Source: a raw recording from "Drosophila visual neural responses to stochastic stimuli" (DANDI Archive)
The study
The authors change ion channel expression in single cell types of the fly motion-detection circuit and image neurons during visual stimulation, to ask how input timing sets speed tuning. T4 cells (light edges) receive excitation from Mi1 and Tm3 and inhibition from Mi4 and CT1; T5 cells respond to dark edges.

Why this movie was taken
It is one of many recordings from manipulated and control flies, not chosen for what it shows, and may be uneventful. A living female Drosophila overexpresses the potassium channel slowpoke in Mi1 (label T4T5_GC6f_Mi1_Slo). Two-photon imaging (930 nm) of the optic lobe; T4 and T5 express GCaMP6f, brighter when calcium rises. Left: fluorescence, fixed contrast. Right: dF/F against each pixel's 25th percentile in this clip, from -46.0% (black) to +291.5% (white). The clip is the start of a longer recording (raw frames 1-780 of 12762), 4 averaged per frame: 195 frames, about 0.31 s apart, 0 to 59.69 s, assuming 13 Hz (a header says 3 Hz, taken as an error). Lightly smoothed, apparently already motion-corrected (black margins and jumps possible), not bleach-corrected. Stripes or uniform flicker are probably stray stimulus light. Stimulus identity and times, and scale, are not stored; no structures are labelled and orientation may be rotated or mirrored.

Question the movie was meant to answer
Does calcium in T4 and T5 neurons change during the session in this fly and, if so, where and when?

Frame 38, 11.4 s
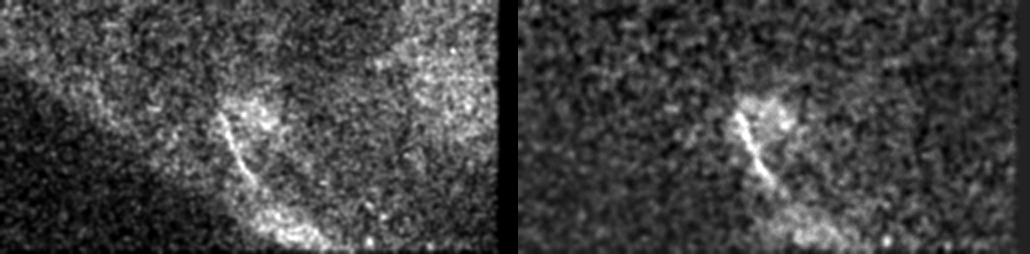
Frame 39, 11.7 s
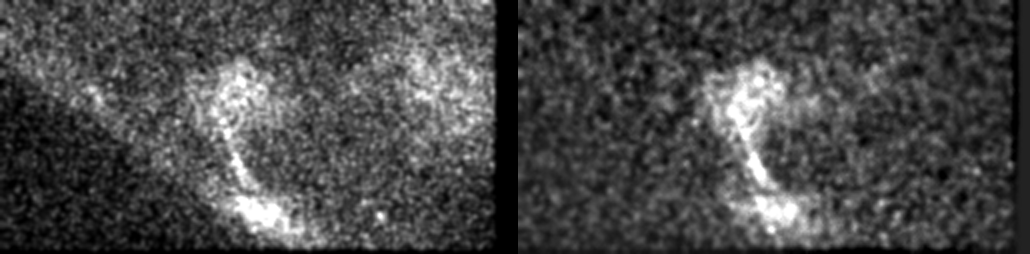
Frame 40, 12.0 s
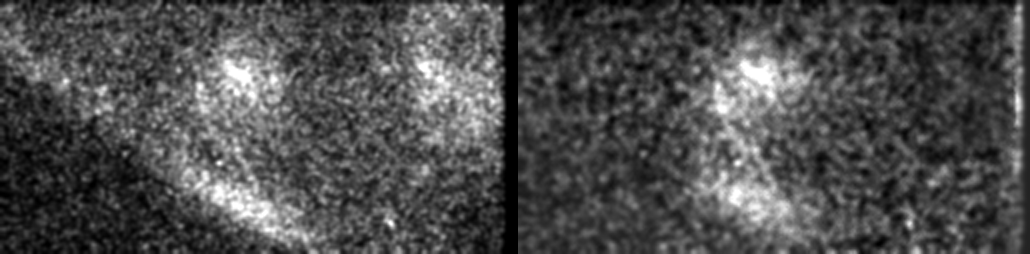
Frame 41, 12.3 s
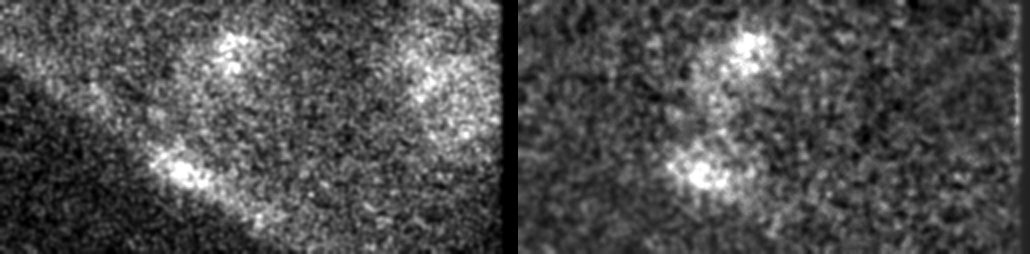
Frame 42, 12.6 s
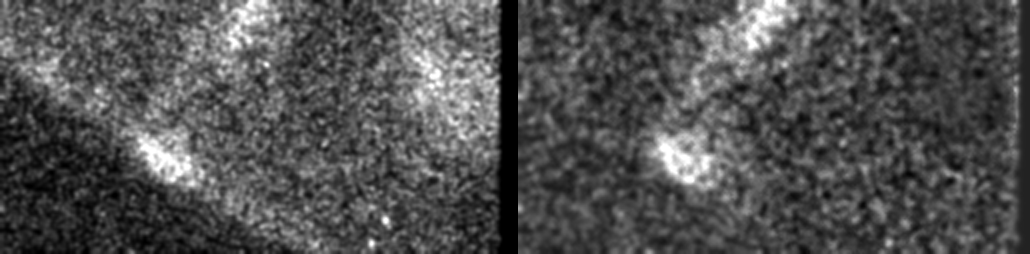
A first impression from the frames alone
Forward and reverse timing may separate response delay from receptive-field position. Seen, using the times in the notes: stray light starts to climb at about 8.6 s and 32.3 s. One border site is active about 4.0 s after the start in one direction (12.6 s) and about 1.5 s in the other (33.8 s). An inner level is active at about 3.4 s (12.0 s) and 2.2 s (34.5 s). Both pairs sum to about 5.5 s although the individual times differ. Inference: one edge moving at the same speed both ways requires a constant sum, equal to sweep duration plus twice the delay. With a light ramp of about 4.5 s the delay would be roughly half a second, including GCaMP6f rise and any error in ramp onset. This supports the edge-sweep reading, and the method could expose a slowpoke effect without knowing the stimulus position.

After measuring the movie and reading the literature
Opposite light sweeps give mirror-image response times
After two brightenings that behave like a bright edge sweeping out and back, 335 of the 345 tissue spots that answered both times did so at mirror-image times, about 0.8 s later in total than stray light predicts; this fits an ordinary response lag and shows no effect of the added potassium channel.

First, what could not be tested. The claim that reversal timing exposes a slowpoke effect needs three things: a stimulus log or light calibration in control flies, raw 13 Hz timing, and many cycles. The log is not stored, and light calibration failed in all five other movies. Only 4-frame averages and one complete ON out-and-back pair were available. That part is unsupported.

The observation itself holds in this fly. Activity travels along the tissue border and an inner band one way at about 11-13.5 s and back at 33-35 s. At 16 of 21 border sites both peaks could be fitted; their times sum to 46.50 s with SD 0.12 s while their difference ranges over 4 s. Thirteen of 15 inner sites give 46.44±0.11 s. On an unbiased grid, 335 of 345 two-peak positions lie within 0.5 s of 46.52 s; shuffling pairs widens the spread sevenfold, and windows without a sweep give no pairs. Departures exist: over coarse tiles the slope is -0.83, and all ten outliers are late.

Leaked light outside the tissue supports a reversal. The second rise fits the mirrored first rise (residual 1.67) better than a repeat (2.67), although the two fitted ramps differ in length by 0.73 s. The light mirror sum is 45.66±0.21 s, and 44.92-46.00 s over analysis choices. Responses exceed it by about 0.8 s, an apparent lag of 0.40±0.11 s. The reader's onset and ramp times were off, but the errors cancelled.

What causes the excess is not seen. Neural delay plus indicator rise is likeliest. Direction-tuned T4 subtypes with displaced receptive fields would add to the same number, and 292 of 637 responding positions passed for only one direction, so the lag is not cleanly separated from position.

The anticorrelation recurs in five of five other movies, clearly in three: two Mi1-slowpoke flies and a Tm3 control. It is weak in the CT1 and TNT movies, and the CT1 movie fails the quiet-window control. Dark-edge pairs agree in only two of five. Its presence in a control makes it ordinary retinotopy under opposing edges.

Processing could not create this pattern: averaging and smoothing blur peaks by about 0.3 s, far less than the 2 s sweep across sites, and registration does not reverse an order. Frame averaging does limit the lag's precision, and the short excerpt removes the third peak.

The record has no such analysis; the paper could not be read. The nearest paper opened, PMC13211874, shows moving ON and OFF edges first in each T4/T5 session. What remains is a technical convenience shown in one movie.

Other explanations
1. Repeated same-direction sweep or uniform brightening: needs positively correlated or common times. Against: r=-0.98 at 16 border sites, shuffles, and the poorer fit of a repeated light ramp. Under 2%.
2. Motion, registration or peak-picking artefact: against, zero pairs in quiet windows in the main movie, peaks well above noise, and frame-by-frame progression. Under 2% in the main movie; cannot be excluded in the CT1 movie, where quiet windows give 127 pairs.
3. Spontaneous travelling wave: against, coincides with the light ramps, reverses with them, similar times in other flies. Under 2%.
4. Receptive-field displacement: the excess is partly because different T4 subtypes answer the two directions, so (x1-x2)/speed adds to twice the lag. 292 of 637 responding positions passed for one direction only, slopes fall short of -1, and outliers are one-sided. Not excludable; about 35% that it shifts the inferred lag by 0.1 s or more.
5. Light-timing error: statistical error 0.21 s on 0.8 s, and choice of region moves the mirror sum over 44.92-46.00. About 5% that there is no real excess.
6. Slowpoke changed the lag: needs a calibrated lag in controls, which failed. Untestable here.

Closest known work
Nearest opened: PMC13211874 (passages read). Same: T4/T5 recordings start with ON and OFF edges moving in four directions, used to pick axon terminals. Differs: no forward-plus-reverse sum or stray-light clock in the passages read. Left as new: only the use of leaked light as a clock when no stimulus log exists, and that only in one movie.
PMC8371135 (passages): receptive fields from bars at known positions with stimulus and imaging timestamps linked; differs by having stored timing.
PMC5582866 (passages and abstract): preferred-direction enhancement and null suppression in all T4/T5 subtypes, so the two directions need not give mirror-symmetric responses; no delay-by-reversal in the passages read.
PMC5047565 (passages): T4/T5 terminals imaged during motion; no delay separation in the passages read.
Combining opposite sweeps to cancel delay is, from memory, routine in periodic retinotopic mapping; searches in checks did not surface a paper, so this is a lead and not a test.

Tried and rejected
- Reader's 32.3 s onset and 4.5 s ramp: replaced by fits.
- Light calibration in the other five movies: failed, with large residuals or mirror sums at the scan edge. 15983398 gave 45.36 s with residual 2.53, but the shift fit was 0.40±0.20 s and its OFF sum sat near the scan edge, so it is not used.
- T5 lag from OFF edges in the main movie: too few pairs.
- Third rise, repeat of first or second: not resolved (residuals 1.03 and 1.09; an earlier apparent preference in a check did not survive a wider scan).
- Exact slope of -1 over the whole field: not confirmed (tiles -0.83), though border sites give -0.99.
- Quiet-window negative control: passed in 5 movies, failed in the CT1 movie.
- First automated scan returned no output; replaced by a check.

